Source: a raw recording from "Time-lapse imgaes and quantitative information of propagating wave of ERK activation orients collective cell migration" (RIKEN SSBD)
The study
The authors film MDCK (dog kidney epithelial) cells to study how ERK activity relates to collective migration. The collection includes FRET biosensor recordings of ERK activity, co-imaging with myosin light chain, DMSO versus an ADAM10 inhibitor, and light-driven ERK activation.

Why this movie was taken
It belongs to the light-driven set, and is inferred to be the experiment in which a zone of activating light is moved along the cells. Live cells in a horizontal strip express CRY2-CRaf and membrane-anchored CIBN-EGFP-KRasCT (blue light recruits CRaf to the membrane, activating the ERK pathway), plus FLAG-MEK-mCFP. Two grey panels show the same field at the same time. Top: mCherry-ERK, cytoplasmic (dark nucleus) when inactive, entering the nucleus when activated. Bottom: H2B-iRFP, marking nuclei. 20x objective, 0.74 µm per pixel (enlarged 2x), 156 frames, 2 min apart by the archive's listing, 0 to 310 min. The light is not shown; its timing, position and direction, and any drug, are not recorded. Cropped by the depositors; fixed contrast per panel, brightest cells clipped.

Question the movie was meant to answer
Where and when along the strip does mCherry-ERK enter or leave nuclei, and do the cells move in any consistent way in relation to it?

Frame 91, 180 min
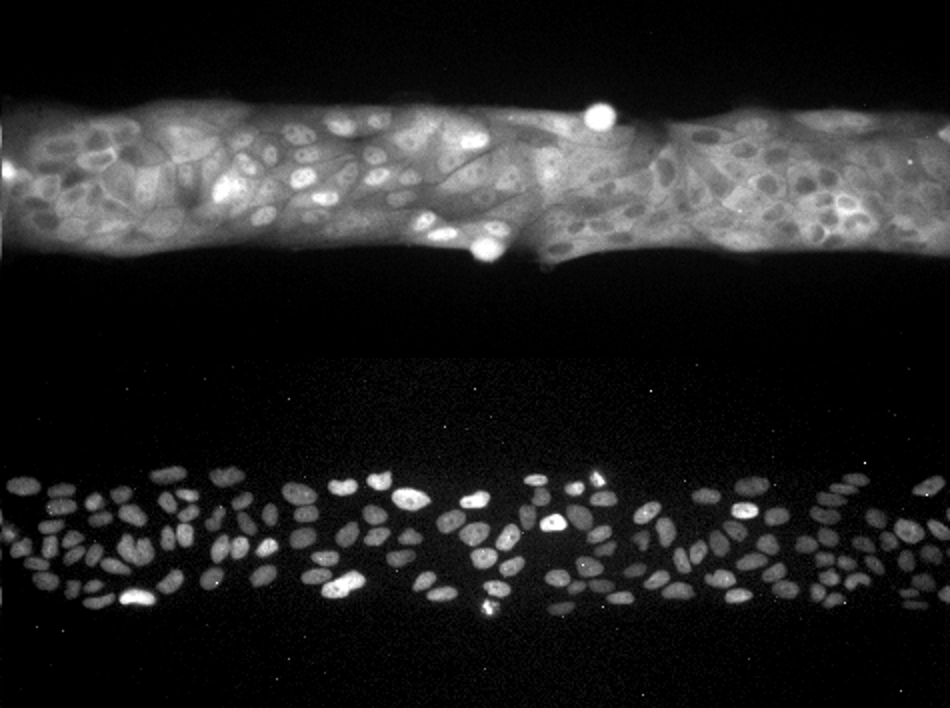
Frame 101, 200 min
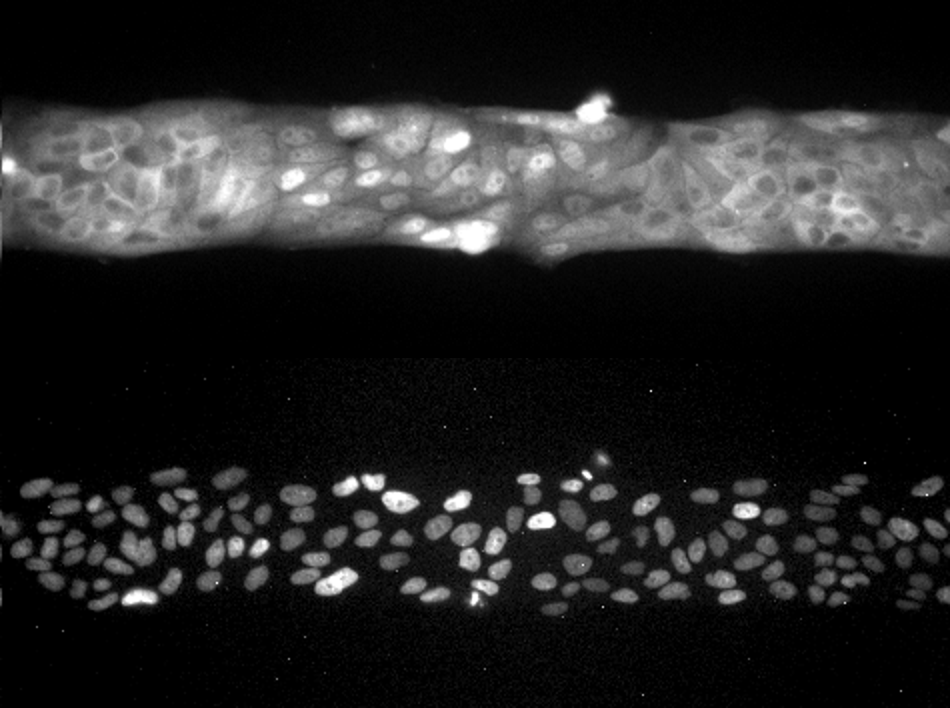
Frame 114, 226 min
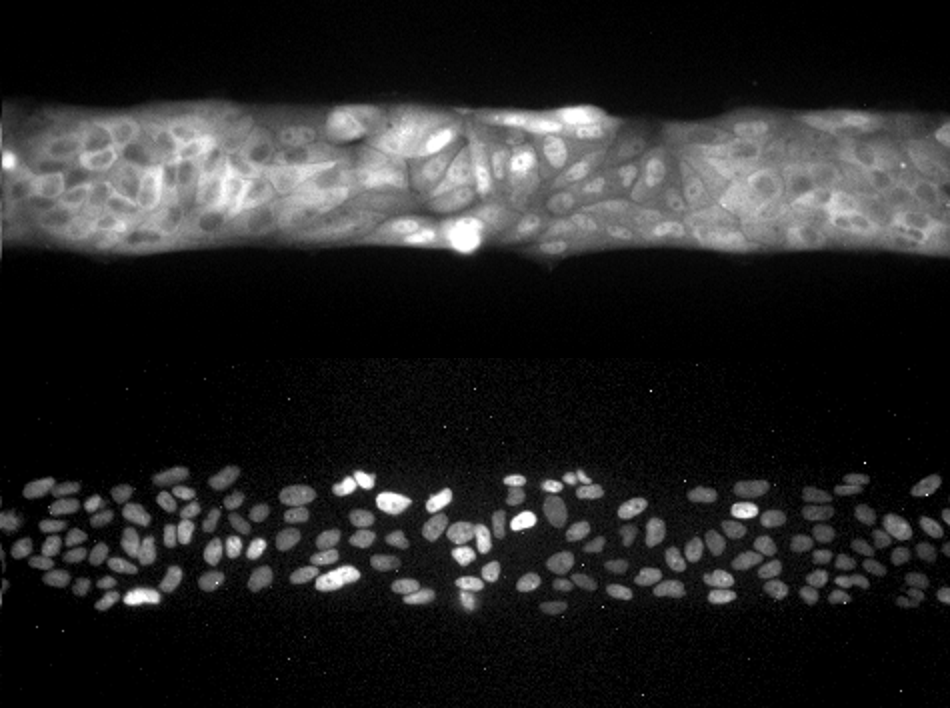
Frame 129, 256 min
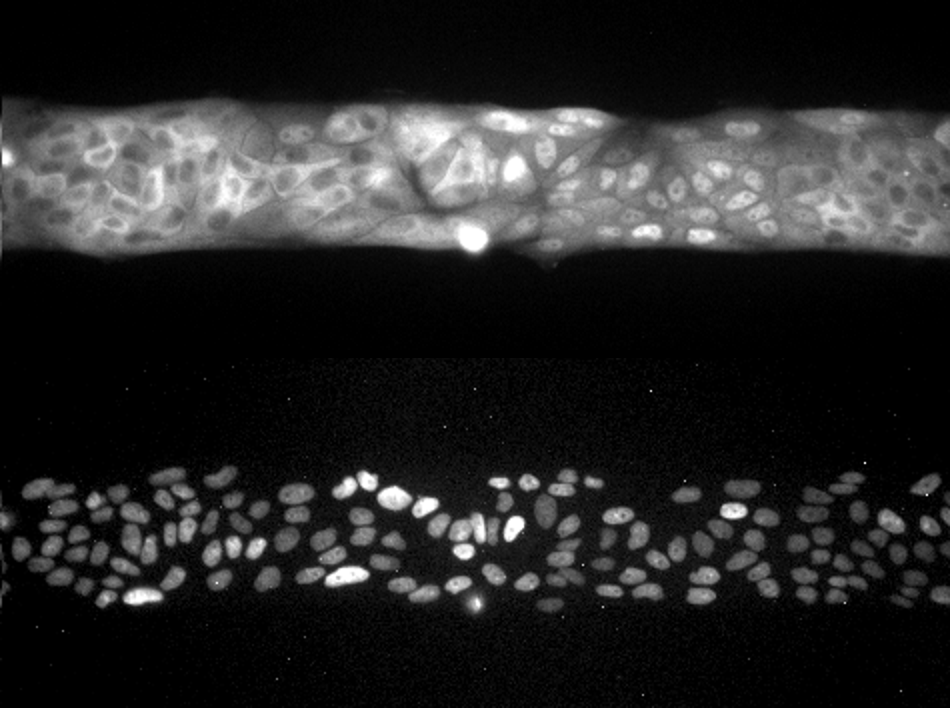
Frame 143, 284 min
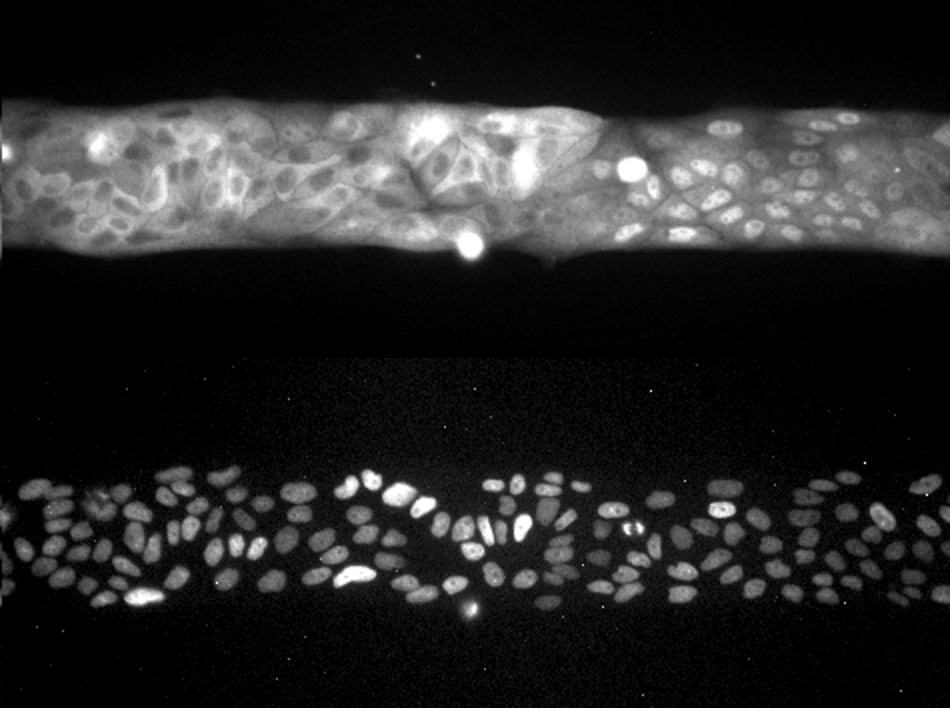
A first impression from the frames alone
After the band passes, ERK settles uniformly low and the earlier mosaic does not return. Seen: at 80–120 min this half was a mosaic with many nuclei matching their cytoplasm. After the band leaves, from about 180–230 to 310 min, crisp dark nuclei predominate and widespread spontaneous re-entry is not evident. Inference: negative feedback after strong MEK–ERK drive, or crowding, may leave a long refractory state that suppresses spontaneous pulses. Thicker, brighter cytoplasm could also make exclusion easier to see.

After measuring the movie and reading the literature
Quiet after light: mostly a return to rest
At the first-lit end of one cell strip, 11 of 20 tracked cells had raised ERK before the light band and only 1 of 20 afterwards, but the same cells had been nearly as quiet an hour earlier and cells lit for longer next door showed no such loss, so a lasting shut-down by light is not shown.

The test that would decide this, a second light pulse with a density-matched never-lit strip of the same cells, is not in the data, and light and drug timing are unrecorded. What can be counted supports the observation at one end of one strip and not for the whole first-activated half.

Tracking nuclei and comparing reporter inside with just outside, 11 of 20 left-end cells had nuclei about as bright as cytoplasm at 76-120 min, and 1 of 20 after the band. Cells with a clear rise fell from 19/20 to 6/20. The state is not frozen: 10 of 19 cells rise at some time after 206 min.

The inferred refractory state is not supported. The baseline was unusual: ERK starts high at the left end, settles by 16-70 min, then 17 of 20 cells rise in a burst by 78-90 min. That burst is the mosaic. Against the earlier low window, the same cells are not significantly lower afterwards (p=0.18), and their change does not differ from that of unlit cells (p=0.87). The neighbouring block, activated for a median 80 rather than 36 min, shows no loss: 2/14 matched before, 3/14 after. Unlit cells at about 200 min have the same level (p=0.94) and similar rises. One never-lit strip shows a spontaneous wave, hours of mostly low ERK after it, and a quiet spell before it.

Several measurements go the other way. From 70-120 min the left fell more than unlit cells (p=0.003). The burst had not clearly decayed before the light came (12/20 fell, p=0.13), and all 20 cells fell further afterwards. Left-end spread between cells is about half that of unlit cells, and temporal variation is below the early window. Unlit cells hardly took part in the burst (2/23 at x 700-920), so they cannot show how it would have ended. Crowding by about 25% and brighter cytoplasm coincide with the quiet; per-cell correlations are weak. Because these are widefield images, cell thickening could account for part of the crisp look, though clipping and focus do not.

I therefore prefer return to rest after a temporary burst, at 0.55. The closest work opened, PMC9189677, already reports fast ERK adaptation when light stops; refractory periods behind ERK waves are modelled and disputed. The likely source, Aoki et al. 2017, could not be read. Interest is low.

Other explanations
1. Crowding steadies or lowers ERK. Seen: nuclei at x 40-240 go from 27 to 33-35; x 240-420, with no suppression, from 21 to 18-20. Against: per-cell density change versus ratio change rho -0.29, p=0.10, n=34; within the left +0.19, p=0.42. A review reports more, not fewer, pulses at higher density. About 0.14.

2. Lasting negative feedback after the light-driven episode (first reader). For: 11/20 to 1/20 matched, 19/20 to 6/20 rising, and a larger fall than unlit cells from 70-120 min (p=0.003). Against: no effect in cells activated about twice as long (80 versus 36 min); no excess fall from 16-66 min; 10/19 cells still rise. Refractoriness from the natural burst is not separable. About 0.13.

3. Visibility or projection. Widefield images mix thickness into the ratio. Left ring signal rose 0.51 log2 units and nuclear signal about 20 grey levels, so nuclei did not empty; brighter cytoplasm explains part of the crispness. Change versus brightness rho -0.30, p=0.09 (n=34); left only -0.25, p=0.28. About 0.10.

4. Undisclosed inhibitor of cell-to-cell ERK spread. The group's later paper says its optogenetic waves worked under such inhibition; the record names no drug and timing is unknown. Continued rises in x 240-420 speak weakly against. About 0.08.

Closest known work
Opened in passages only, not in full.
Nearest: PMC9189677: CRY2-based optoFGFR and optoSOS with an ERK reporter in NIH3T3. Same: light-driven ERK falls quickly when light stops; ERK-RAF and RSK2-SOS feedback. Differs: fibroblasts, receptor or RAS input; no test of spontaneous pulses afterwards in the passages read. Left as new here: only a possible local, temporary loss of spontaneous rises after RAF drive in an MDCK strip, not shown to be caused by the light. 
PMC6220176: argues against a true ERK-level refractory period, while citing refractoriness to repeated growth factor. 
PMC11902151: simulated ERK fronts in channels with a refractory tail, cycle 66.5 min by default. 
PMC9573968: review describing Aoki 2017, light-inducible RAF and the mCherry-ERK2 reporter, and density-dependent pulses. 
PMC8548211: MDCK ERK waves and EGFR ligands; gives the source citation. 
PMC7892579: same group's model; mentions optogenetic waves under inhibited propagation. 
Not opened: PMC9499537, ERK waves from apoptotic cells.

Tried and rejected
- Ratio with panels split at row 354: rejected, H2B offset by 6 rows; repeated with offset 0,0 confirmed at frames 71 and 146.
- Prominence-based pulse counts: few and threshold-dependent (left at 0.15: 1 at 16-70, 6 at 70-120, 1 at 200-254, 6 at 256-310). They do not show a steady post-band loss, and favour neither side clearly.
- Focus jump as cause of the 72 min rise: H2B sharpness flat.
- Single-source radial wave for the burst: not supported; rise times scattered, origin open.
- My earlier statements that the unlit end 'largely' meets the refutation condition, and that reduced temporal variability is specific to the left, were narrowed: unlit matched fraction falls only 0.23 to 0.15 over the relevant time, and temporal SD of post-band left versus unlit is not different (0.039 versus 0.048, p=0.30).
- FigureS4 opened, not analysed.

